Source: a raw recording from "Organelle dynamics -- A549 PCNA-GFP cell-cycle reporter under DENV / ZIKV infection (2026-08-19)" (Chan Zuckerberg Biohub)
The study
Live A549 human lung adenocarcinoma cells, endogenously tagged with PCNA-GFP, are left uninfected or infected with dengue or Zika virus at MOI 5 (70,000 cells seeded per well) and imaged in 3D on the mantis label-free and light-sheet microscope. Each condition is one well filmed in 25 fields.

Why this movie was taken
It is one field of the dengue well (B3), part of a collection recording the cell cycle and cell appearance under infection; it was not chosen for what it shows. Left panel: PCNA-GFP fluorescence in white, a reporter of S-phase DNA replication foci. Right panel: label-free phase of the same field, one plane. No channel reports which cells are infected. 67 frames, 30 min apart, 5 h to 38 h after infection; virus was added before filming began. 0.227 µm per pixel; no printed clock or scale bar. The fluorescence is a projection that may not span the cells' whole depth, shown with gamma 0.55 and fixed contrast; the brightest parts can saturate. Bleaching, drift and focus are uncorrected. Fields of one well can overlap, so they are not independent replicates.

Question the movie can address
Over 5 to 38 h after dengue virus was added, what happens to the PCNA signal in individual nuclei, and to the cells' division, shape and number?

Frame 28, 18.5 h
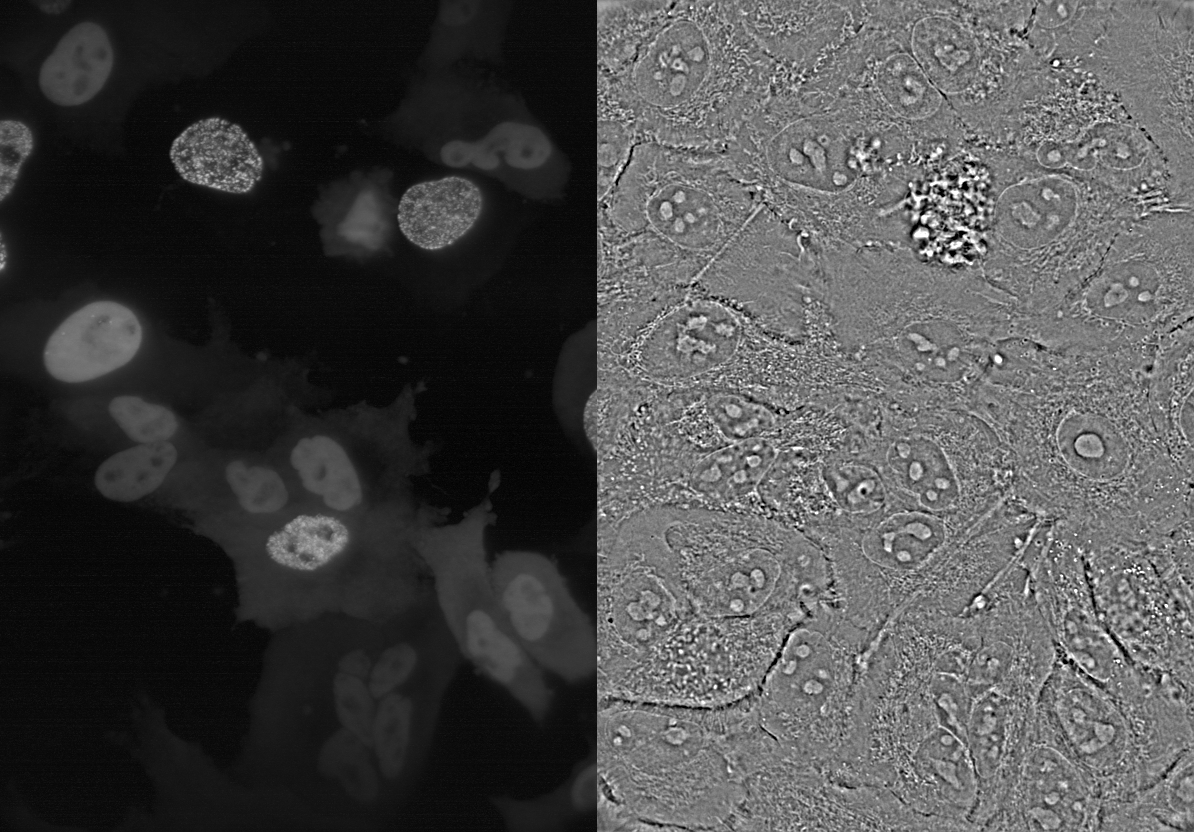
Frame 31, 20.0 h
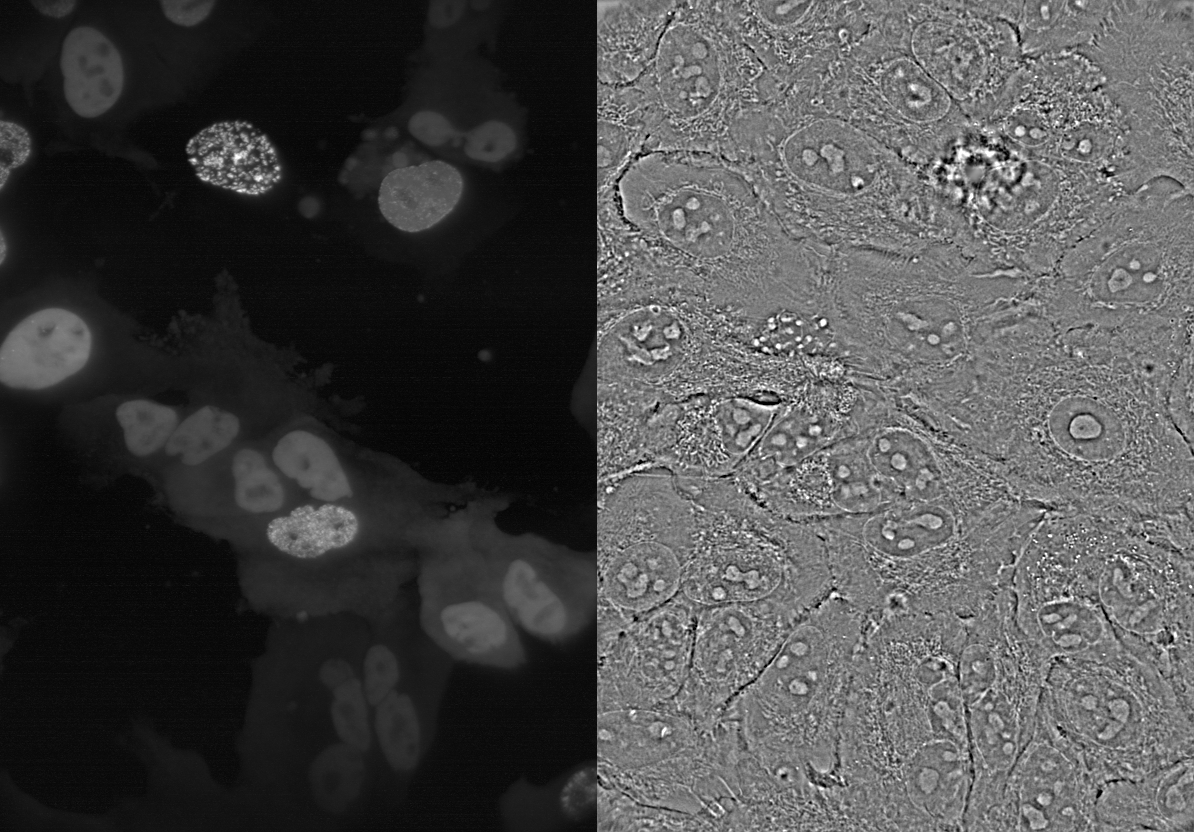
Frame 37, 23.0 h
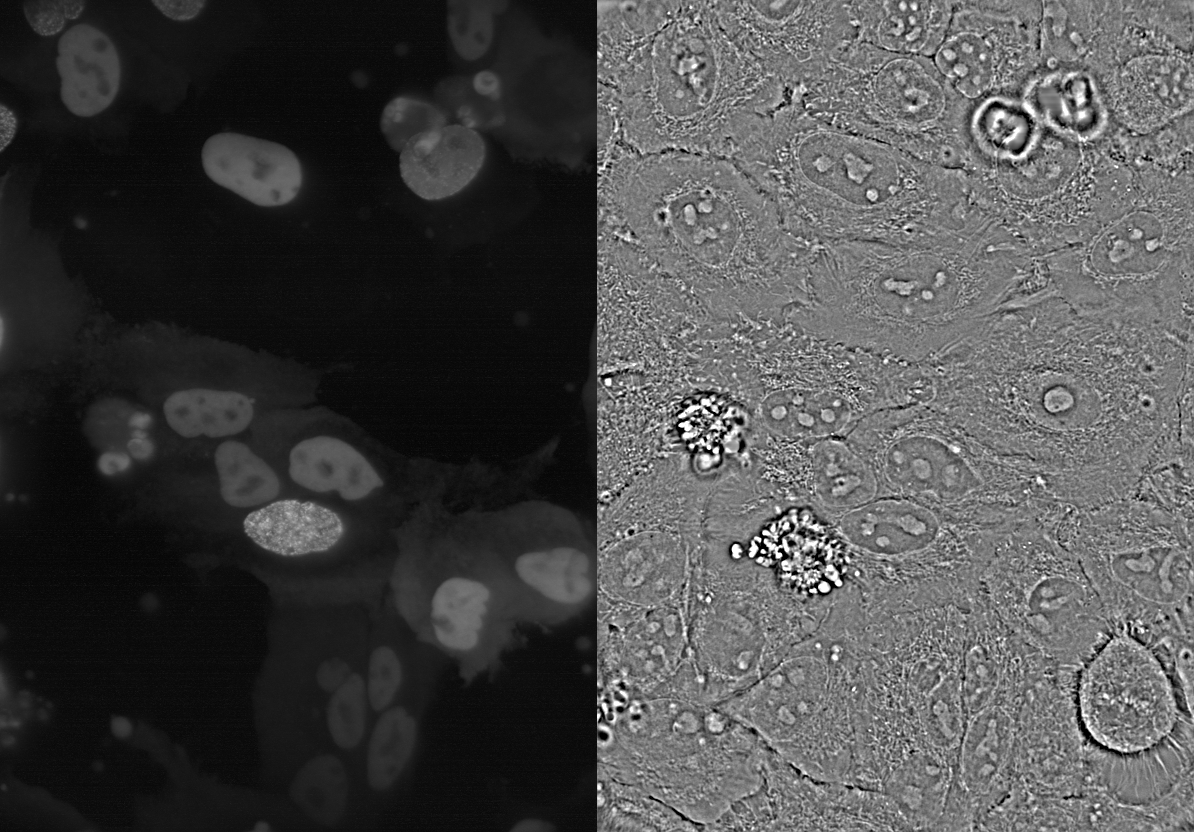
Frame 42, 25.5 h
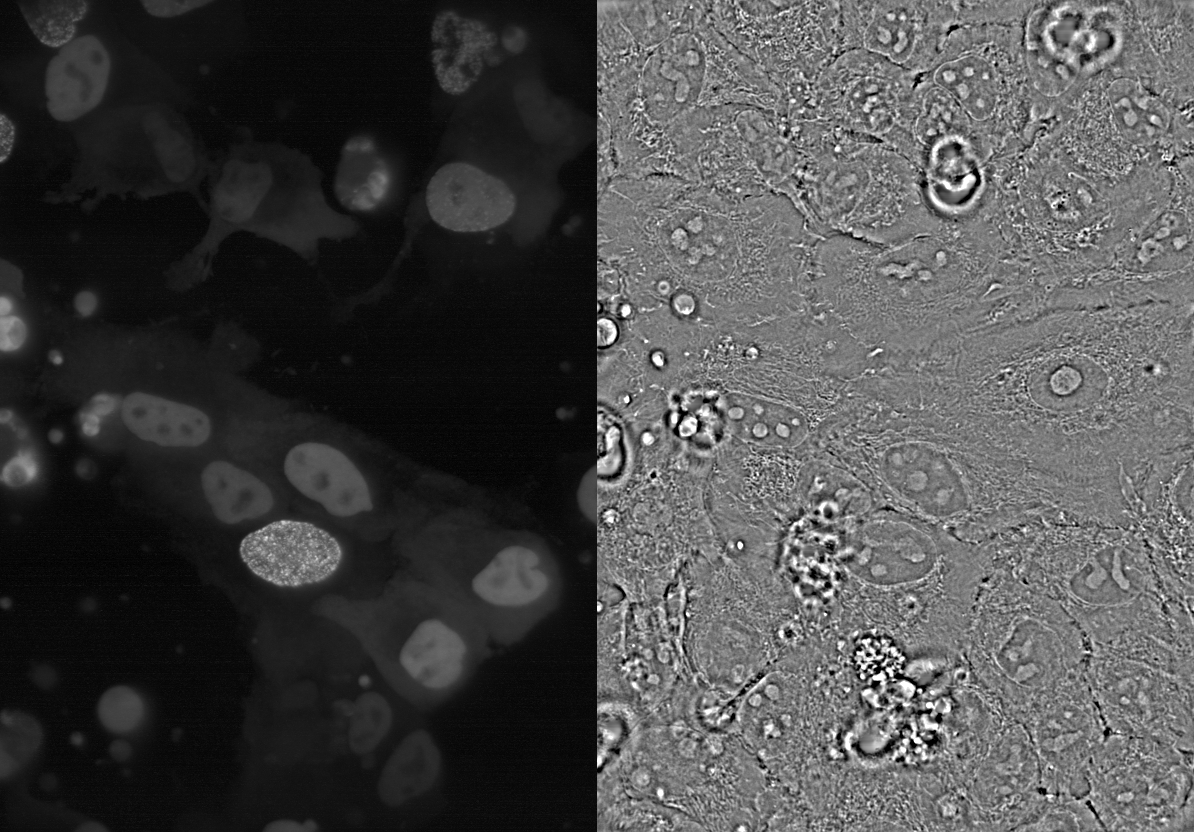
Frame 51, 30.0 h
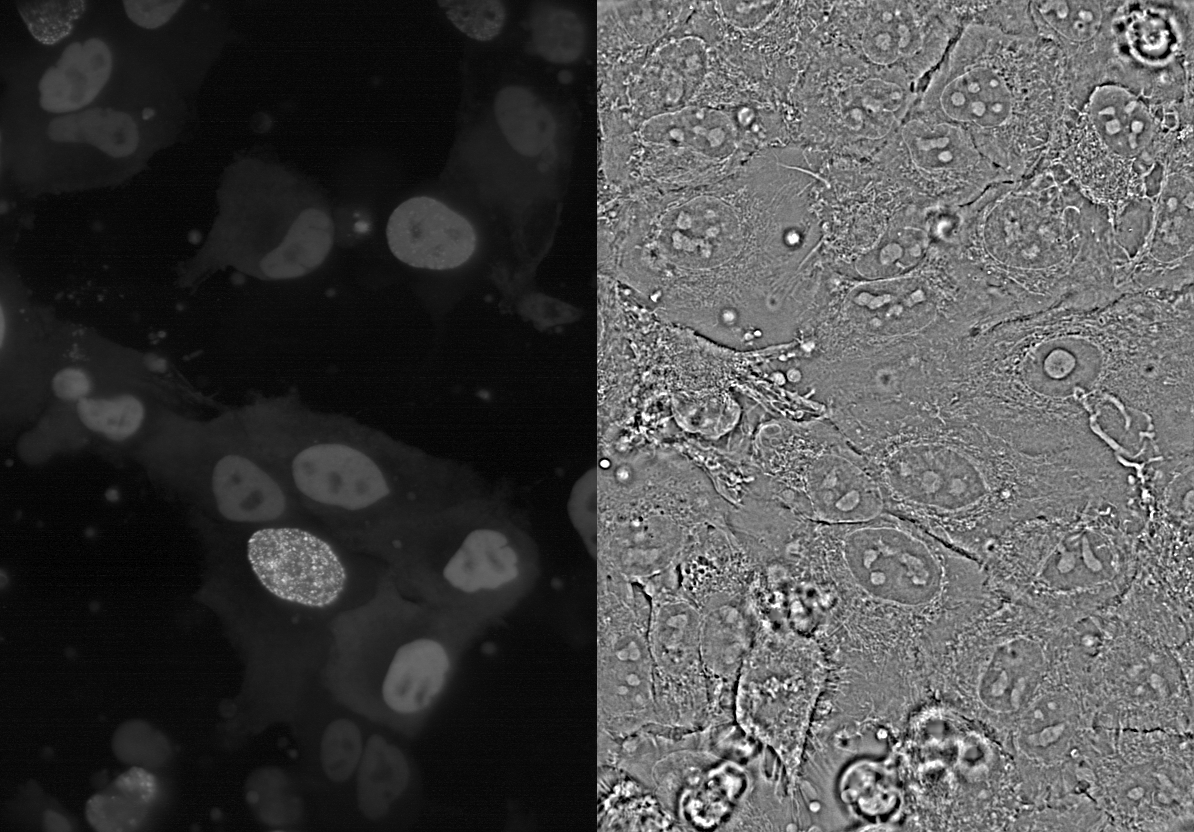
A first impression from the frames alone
Replication foci are lost without a coarse late-S stage, then about 16 h almost even and undivided, then death. Seen: dense puncta fade between 18.5 and 20 h and PCNA stays nearly even, with faint grain and rim spots, until collapse at 36-36.5 h. Other S-phase nuclei keep sharp foci, so focus alone does not explain it. The fading coincides with the breakup of an adjacent dying cell. Inference: clamps were unloaded early with S/G2 arrest. The residual grain also permits very low-level replication or repair.

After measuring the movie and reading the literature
Dengue-well nuclei lose DNA-copying sites early
In a dengue-exposed well, a nucleus that had been copying its DNA for about 10 hours lost most of its copying sites within about an hour, skipped the usual late stage, did not divide and died 17 hours later; in three fields of that well 10 of 26 scored nuclei lost these sites early, fully or partly, against 0 of 16 in two uninfected fields.

Untested here: whether DNA synthesis stopped, whether the genome was unfinished, whether these cells were infected, and the cause. Those need EdU, DNA content and viral antigen, which the movies lack.

Cells copying DNA gather the clamp protein PCNA into foci: clumps early, fine dots in mid S, large bright blobs late, then an even G2 nucleus and mitosis. All 16 scored uninfected exits follow this, peaking at contrast 0.41-0.57; several divide about 3.5-4 h later, though one stayed even and undivided for over 6 h to the end of filming.

The nucleus singled out by the first reader enters S at 8.5 h and reaches the fine pattern. Between 18.5 and 19.5 h its contrast halves from 0.21 to 0.10 with no blob stage. Size is unchanged and total PCNA falls about 9%. By 25 h its texture equals its own G1. It does not divide and collapses at 36-36.5 h. Another nucleus sharpens in the same frames and phase stays crisp. The observation is confirmed.

Across three dengue fields, 10 of 26 exits lose foci early; uninfected, 0 of 16 (Fisher p about 0.007, by hand; my earlier total of 24 was short by two). S length agrees: 5-11.5 h in the six early nuclei with both ends seen, 13.5-20 h in six uninfected, although the early nuclei were selected for early loss. Against the reading: only 5 of the 10 fall to about the spot density of control G2; the others keep more grain, and complete loss alone is not significant (p about 0.08). Sixteen of 26 dengue exits were normal or nearly so. One well per condition, non-blind scoring and possible overlap mean this describes these movies and does not prove a virus effect. None of the 10 was seen to divide, but several were followed for only a few hours.

The images are projections of part of the depth, reduced in size. That could hide foci in one nucleus and blunt small ones; it would not easily hide the late blobs in 10 dengue nuclei and none of 16 controls, but only the 3D stack settles it.

The interpretation is partly supported: early loss of PCNA foci is shown; clamp unloading and arrest are inferred. The neighbour's death is not necessary, since a touching pair elsewhere lost foci before its visible neighbour died. Apparent return of foci in two nuclei rests on frame-edge views.

The nearest opened paper shows hydroxyurea dissolving PCNA foci within minutes (PMC11765805). What is left as new is the event in a dengue well, without recovery or division seen. RNase L in dengue-infected A549 cells (PMC8177694) is only a speculative cause. Zika work describes forced mitosis instead. No dengue report was found in a limited search.

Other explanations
1. Normal completion with the coarse stage between frames: control late S lasts about 3-6 frames and S is longer; about 8%.
2. Focus, projection or bleaching: other nuclei sharpen in the same frames and phase stays crisp; foci outside the projected slab of one nucleus cannot be excluded without the 3D stack; about 7%.
3. A neighbour's death as trigger: for the target the adjacent cell breaks up at 18.5 h and its debris touches the nucleus. In 0014 the touching pair lost foci at 13-14 h, before the visible adjacent cell died at about 15.5 h, so it is not necessary there; frequency against chance was not tested. Contribution to the target about 20%.
4. Checkpoint or p21 arrest in a G2-like state: fits the target's long even phase; not measured; about 30% as mechanism.
5. Fork stalling from shortage of nucleotides or protein: fits speed and patchiness; two nuclei (0014 tracks 52, 71) seem to regain foci 3-6 h later, but both lie at the frame edge; about 35% as mechanism.
6. Early stage of dying unrelated to a replication programme: several of the early nuclei die 2-7 h after loss (38, 15, 71); the target lives 17 h; about 15%.
7. Well, crowding or subclone difference not due to virus: one well per condition; about 25%.

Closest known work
Nearest: PMC11765805 (passages opened). Hydroxyurea dissolves PCNA foci within minutes in live cells, leaves residue in the largest foci, and foci re-form on release. Same: fast clearing in S with residue. Differs: drug, no virus, cells recover and divide. Left as new: the event in a dengue well, without recovery or division seen.
PMC8177694 (passages opened): dengue-2 in A549; RNase L on in most but not all infected cells, host mRNA loss and export block. Same cell line and virus type. Differs: DNA replication not measured.
PMC9093132 (passages opened): Zika in neural progenitors; DNA damage, checkpoint kinases not activated, unscheduled mitosis. Differs: mitosis is forced, here none is seen; fixed cells.
PMC10359942 (passages opened): amino-acid or glutamine removal halts the cycle at once. Differs: no virus, other reporters.
PMC9937006 (abstract only): coronavirus S-phase arrest through DNA polymerase delta.
PMC5364389 (abstract only): S-phase damage, p21 and arrest.
PMC5464964 (abstract only): endogenous PCNA reporter.

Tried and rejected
Field-wide defocus or bleaching (rejected). Persistent replication as the meaning of the late grain: not needed at 25-32 h, when spots equal the nucleus's own G1, but spots exceed baseline at 19.5-21.5 h and 33-35.5 h. Neighbour death as a necessary trigger (rejected for the pair). A check tracking merged or lost the target at frames 27-28, 36-39 and 65-67; a check tracks and crops used. Not counted as early: 0110 tracks 7 and 79 (merged or edge), 61 (gradual fade without a clear exit) and 150 (dying). Main track 24 kept foci over 22 h with a partial coarse stage, a different abnormality. Tracks not hand-corrected. One further uninfected exit (0106 tracks 10/49, peak 0.53) was coarse but not in the automatic list. The dengue total of 26 is 21 accepted from the automatic list plus five added from crops or looser rules (0014 tracks 28/51, 38, 58; 0110 track 24; 15 and 21 were already listed), so it can shift by a few. Zika not scored: crowded, dim late nuclei, 4 coarse exits seen and some fading nuclei.

